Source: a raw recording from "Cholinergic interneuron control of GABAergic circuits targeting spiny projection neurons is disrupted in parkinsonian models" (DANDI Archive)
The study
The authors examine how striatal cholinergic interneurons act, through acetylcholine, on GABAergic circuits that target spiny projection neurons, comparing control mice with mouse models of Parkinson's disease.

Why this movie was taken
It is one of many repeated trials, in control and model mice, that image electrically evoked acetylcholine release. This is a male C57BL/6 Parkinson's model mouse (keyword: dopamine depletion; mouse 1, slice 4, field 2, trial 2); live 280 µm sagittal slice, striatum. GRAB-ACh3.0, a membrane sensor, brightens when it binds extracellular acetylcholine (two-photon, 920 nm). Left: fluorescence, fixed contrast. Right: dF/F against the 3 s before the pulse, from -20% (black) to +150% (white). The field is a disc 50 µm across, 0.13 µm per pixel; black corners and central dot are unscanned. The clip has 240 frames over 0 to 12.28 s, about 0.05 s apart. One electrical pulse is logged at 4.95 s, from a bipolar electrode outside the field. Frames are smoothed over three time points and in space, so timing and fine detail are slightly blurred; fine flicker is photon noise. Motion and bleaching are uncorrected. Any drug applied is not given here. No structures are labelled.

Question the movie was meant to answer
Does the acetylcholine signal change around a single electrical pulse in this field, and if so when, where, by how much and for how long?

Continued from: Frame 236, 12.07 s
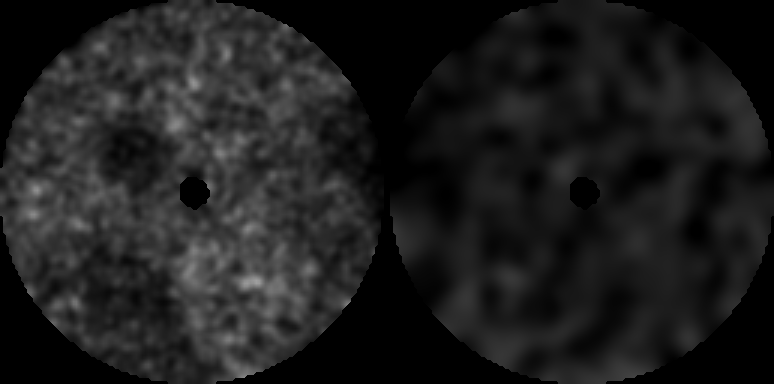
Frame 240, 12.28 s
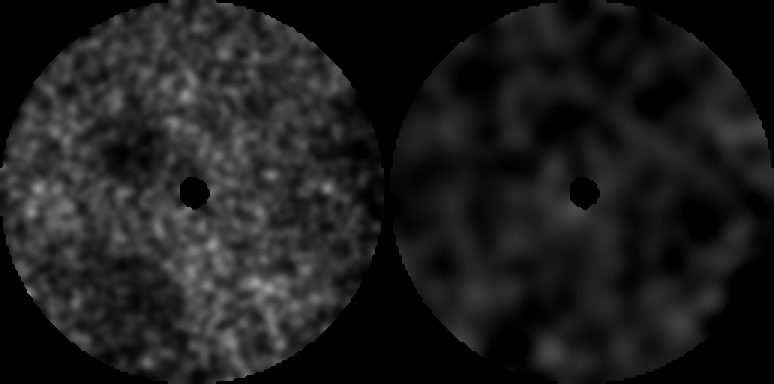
The neuropil ends the recording at its resting acetylcholine level, more than 7 s after the pulse, with no new release or pause visible in these last 0.2 s. One patch at the field's edge lifts to perhaps 20-30% above baseline at 12.18-12.23 s and is already fading at 12.28 s. It lies over dim, sensor-poor tissue and does not spread, so photon noise stretched by temporal blending explains it better than release from a local axon.

The lasting offset of about 5% below baseline still fits bleaching best. The terminals probably returned to their usual tone after one brief, field-wide release, but this trial cannot show whether that tone, muscarinic autoinhibition or vesicle supply is altered by dopamine loss.

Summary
Striatal cholinergic axons form a dense mesh, and GRAB-ACh3.0 on nearby membranes reports the acetylcholine they release. From 0 to 4.83 s the neuropil rested, with noise-like flicker and a slow dimming of about 5% that is most simply bleaching; steady tonic acetylcholine would be hidden in the baseline. Around the pulse logged at 4.95 s, sensor binding rose together across tens of micrometres, first visible at 4.88 s because frames are blended in time. It climbed steeply at 4.93 s and peaked near 4.98-5.04 s. The centre led the rim by part of a frame, probably from scan order. The pulse probably made many axons release almost together, faster than esterase could clear the transmitter.

Occupancy was falling everywhere in the neuropil by 5.09 s, and the neuropil was near rest by 5.60 s and at rest by 5.91 s. Esterase breakdown followed by sensor unbinding probably explains this fast, nearly exponential fall. No second release or clear pause followed up to 12.28 s. The late offset of about 5% below baseline continues the dimming seen before the pulse. The large sensor-poor area, probably a fibre bundle, rose only about 20%.

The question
Yes: the acetylcholine signal rises once, locked to the pulse. Most neuropil reaches about 65-95% above baseline (median 83%; whole field 76%) within roughly 0.1 s, falls by nearly half between 5.04 and 5.14 s, decays with a time constant near 0.18 s and is over within 1 s. It fills the neuropil and is weak only in the large sensor-poor area. The presumed soma looks weaker in dF/F mainly because that ratio is damped over dim tissue; its raw fluorescence rises nearly in proportion. The movie answers this clearly for this field and trial: compare 0.00 and 4.47 s with 4.93-5.04 s, then 5.19 and 5.91 s. Exact onset is only partly answered, because blending blurs it by about a frame and also blunts the peak. An earlier trial in the same field gave the same time course (65% field peak, 0.17 s). One trial cannot show an effect of dopamine depletion.

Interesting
1. Neuropil beside the presumed soma, a patch toward the opposite edge and one at the upper rim responded more strongly, still reading about 55-60% at 5.19 s, and decayed roughly in step with their surroundings. The pattern of strong and weak responses largely recurs in the other trial of this field (correlation about 0.8), though less distinctly for the opposite edge. These areas may receive denser cholinergic release or carry more functional sensor. Confidence is fairly high that they differ, low on why. A saturating acetylcholine application and post-hoc VAChT staining would help.

2. The signal fell quickly, without an obvious slow tail. Two other depleted fields, one from another mouse, decayed with time constants near 0.2 s, while one control field peaked similarly (77%) but decayed more slowly, near 0.4 s, and rose again by about 5% some 3 s later. Here no such late rise appears. One control field with unknown drug conditions cannot establish a group difference. In other striatal slices an esterase inhibitor prolonged this sensor's signal without changing its single-pulse peak (PMC13449880), so clearance can set the decay. Confidence is moderate for the time course, low for the mechanism, since unbinding and the duration of release also matter. Blocking esterase, nicotinic receptors or muscarinic autoreceptors in turn, in both groups, could separate these.

3. No clear dip followed the peak, although cholinergic neurons in slices pause for about 0.6 s or longer after brief thalamic excitation, and this pause is lost in parkinsonian mice treated chronically with L-DOPA (PMC12187130). The pause may be absent, smaller than the few percent measurable here or hidden by low tone; dopamine lesion alone slows interneuron firing (PMC7380940). Confidence is low. Averaged trials, recordings from the interneurons, and an antagonist to measure tonic sensor occupancy, compared with control slices, could separate these.

